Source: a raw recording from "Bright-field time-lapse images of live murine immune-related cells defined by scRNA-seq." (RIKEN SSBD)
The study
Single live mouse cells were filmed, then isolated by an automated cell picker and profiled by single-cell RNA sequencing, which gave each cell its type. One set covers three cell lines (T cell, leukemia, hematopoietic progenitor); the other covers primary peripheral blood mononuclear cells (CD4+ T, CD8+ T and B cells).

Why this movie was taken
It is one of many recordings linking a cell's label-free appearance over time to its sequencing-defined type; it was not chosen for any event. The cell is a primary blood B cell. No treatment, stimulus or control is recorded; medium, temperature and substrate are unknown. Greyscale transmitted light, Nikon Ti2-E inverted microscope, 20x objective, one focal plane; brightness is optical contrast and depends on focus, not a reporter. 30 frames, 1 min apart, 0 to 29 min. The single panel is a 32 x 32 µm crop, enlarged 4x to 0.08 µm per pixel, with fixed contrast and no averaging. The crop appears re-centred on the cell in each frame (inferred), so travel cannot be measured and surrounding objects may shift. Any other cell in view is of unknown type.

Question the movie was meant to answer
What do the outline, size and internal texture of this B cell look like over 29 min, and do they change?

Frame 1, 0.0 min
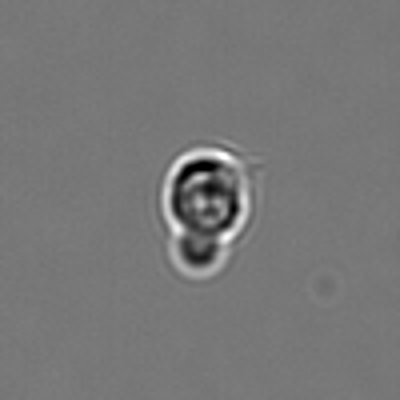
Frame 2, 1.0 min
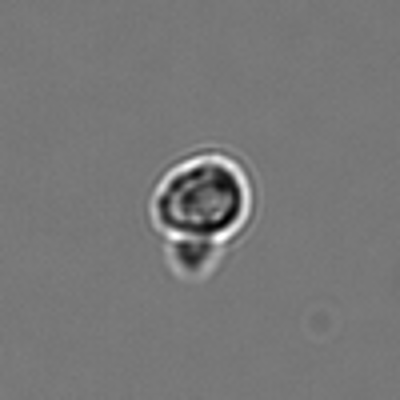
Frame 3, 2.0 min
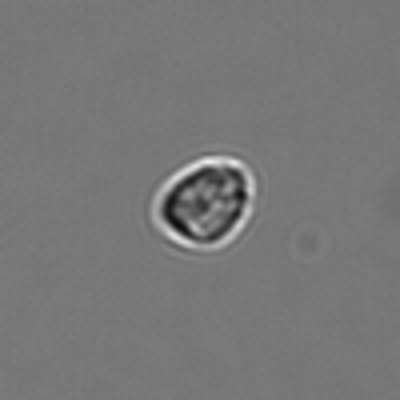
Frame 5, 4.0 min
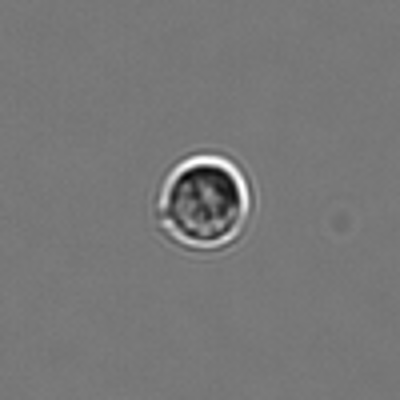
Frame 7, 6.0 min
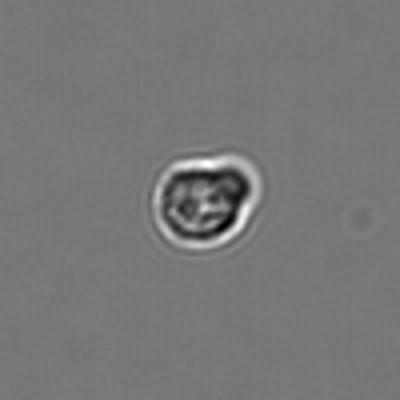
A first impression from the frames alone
The lobes of every episode occupy nearly one spot on the dish, whichever side of the cell they emerge from. I read lobe centre minus neighbour centre off the contact sheets (rough, about ±0.5 µm). At 0, 6, 17, 18, 21, 22, 24, 27, 28 and 29 min the lobes fall within a patch about 1.5 by 1 µm, roughly 10 µm from the neighbour. At 24 min I used the larger out-of-focus object as reference. Over the same frames the body centre ranges over about 8 by 8 µm, and the lobe points in every direction relative to the body. A clear lobe is visible when the body centre is more than about 2.3 µm from the spot. It is absent when the body sits on the spot (2-4, 7-13, 19, 23 min). The 14 and 15 min caps also point roughly at it. The notes read these as separate blebs breaking out at different poles. A simpler reading is one persistent structure that the body repeatedly covers and uncovers: an anchored foot or uropod of this cell, or a small particle, platelet or cell fragment stuck there. This would explain why lobes were 'run over' and not retracted, and why rotation had to be invoked so often. It also weakens the bleb-as-front reading. Which structure it is remains inference.

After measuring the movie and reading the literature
Blood B cell's bulge always faces home
As one blood B cell wandered over about ten micrometres, its smooth round bulge pointed back toward the same place on the dish in all 13 frames where the bulge was seen, but the bulge travelled with the cell on the longest trips, so it is not glued to that place and why it faces there is unknown.

Tests that cannot be run here come first: adhesion to the dish, identity of the lobe, and whether it persists while hidden. One test came out against the anchored reading: a lobe simply carried at constant reach toward home predicts its positions better than a fixed spot does (0.67 vs 1.60 um rms, 13 frames).

What is seen. The crop follows the cell, but the faint background texture restores dish coordinates, and the neighbour is still to about 0.15 um in them. The file is a recentred, fourfold-enlarged single-plane excerpt without averaging or projection. Recentring is undone and cannot create the pattern; enlargement limits fine detail (0.32 um native pixels), and overlap of lobe and body in one plane can hide the lobe, so absence does not mean retraction.

The body wanders over about 10 um. In the reader's ten frames the lobe stays within 2.8 x 1.6 um, but that list omits 1, 25 and 26 min. At 1, 24 and 25 min the lobe is 2.2-3.3 um off the spot, still next to the body; at 1 and 25 min the spot is near bare background. An immobile stuck particle is contradicted.

What survives is direction. All 13 visible lobes, in five of five episodes, face within 14 degrees of a home computed only from body positions in lobe-free frames. Trailing or leading behaviour matches only 5 of 10 testable frames each. Rotating whole episodes at random never gives equal clustering (0 of 50,000). The lobe is seen when the body is more than about 2.3 um away and not when it sits on the place, with 15 min as an exception.

Reading. I favour, at about 0.4, a compliant adhesive or tethered pole about which the body pivots and stretches; reach grows with distance (r = 0.80). Against it, the lobe still faces home after leaving the spot, which needs an unseen link, and a clear lobe is missing at 15 min. A carried polar lobe without dish contact (0.3) and an attached platelet or fragment (0.22) remain open. Return to the spot after drag-off was followed once.

This is one cell. None of five other movies shows such a lobe (16 frames viewed in four of them, all 30 in one); a second B cell that stays in place has protrusions that do not face home. The record reports nothing of it. The nearest work opened describes B cells pivoting around a non-displacing adhesive patch; what may be left as new is a visible lobe that faces such a place while moving off it. Interference reflection with membrane and CD41 labels would decide.

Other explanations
1. Particle, platelet or fragment stuck immobile to the dish: contradicted at 1, 24 and 25 min. About 0.02.
2. Lobe carried by the cell with no dish link: a polarity, bleb or front/rear that faces home because the cell travels out and back. For: constant reach toward home predicts position at 0.67 um rms vs 1.60 for a fixed spot; the body's next move >=0.8 um is toward the lobe (within 53 deg) in 7 of 10. Against: it does not say why 13/13 face home, as trailing and leading rules each match only 5 of 10 within 30 deg. About 0.30.
3. Platelet or fragment attached to the cell: for, narrow-necked round lobe at 25 min and halo width 3.4-4.2 um in 11 of 13 frames (4.6 and 4.9 at 21 and 29); against, broad merger at 21 and 29 min and no separate object at 15 min. About 0.22.
4. Independent blebs in random directions: rejected (episode rotation 0 of 50,000). About 0.02.
5. Recentring, stage drift or registration: excluded as cause by the still neighbour. About 0.02.
6. Choice of frames: real; it made the patch look tighter and hid the drag-off, but home-facing holds with all 13.
About 0.02 is left for other causes.

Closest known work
Nearest opened: PMC8880896 (passages), a model paper summarising Rey-Barroso et al. (its ref 16, not opened): on fibronectin individual B cells float, step or walk, or pivot around a sustained adhesion patch that does not displace. Same: a B cell confined about one place with the body swinging round it. Different: here a visible lobe faces the place and moves off it; substrate unknown; adhesion not imaged; one cell. Left as possibly new: the home-facing lobe that is carried off and later back at the same site.
PMC2994845 (opened, passages): calpain-blocked T cells keep the trailing edge attached and elongate until the link ruptures. Different: T cells, inhibitor, ICAM-1, no return reported in the passages read.
PMC7010256 (opened, passages): CLL cells polarise spontaneously into front and uropod; no anchoring in the passages read.
PMC9627044 (opened, passages): B cell migration; nothing on anchoring found.
PMC3656870 (abstract only): monocyte membrane tethers anchored by alpha4beta1/VCAM-1 under AFM pulling.

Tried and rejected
Automatic neighbour finding failed at 5, 24 and 25 min; replaced by background-texture registration. Single-frame rotation and permutation nulls are too easy, so I rotated whole episodes and compared fixed-spot, constant-reach, capped-reach and linear-reach models with episodes left out. My first reading, a foot that holds its place until about 4.4 um and is then dragged, is weakened: capped reach (rms 0.78 um) is worse than constant reach (0.67) and linear stretch (0.55). Automatic residuals outside the lobe frames point away from home: 2, 14, 15, 20 and 23 min at 135-168 deg; they look like thin protrusions or tails in most of these, but at 15 min this is a frame where a home-facing lobe was expected, so it also counts against the anchor. Inscribed-circle radius fails at 5, 10 and 19 min. Lobe width cannot tell bleb from platelet.

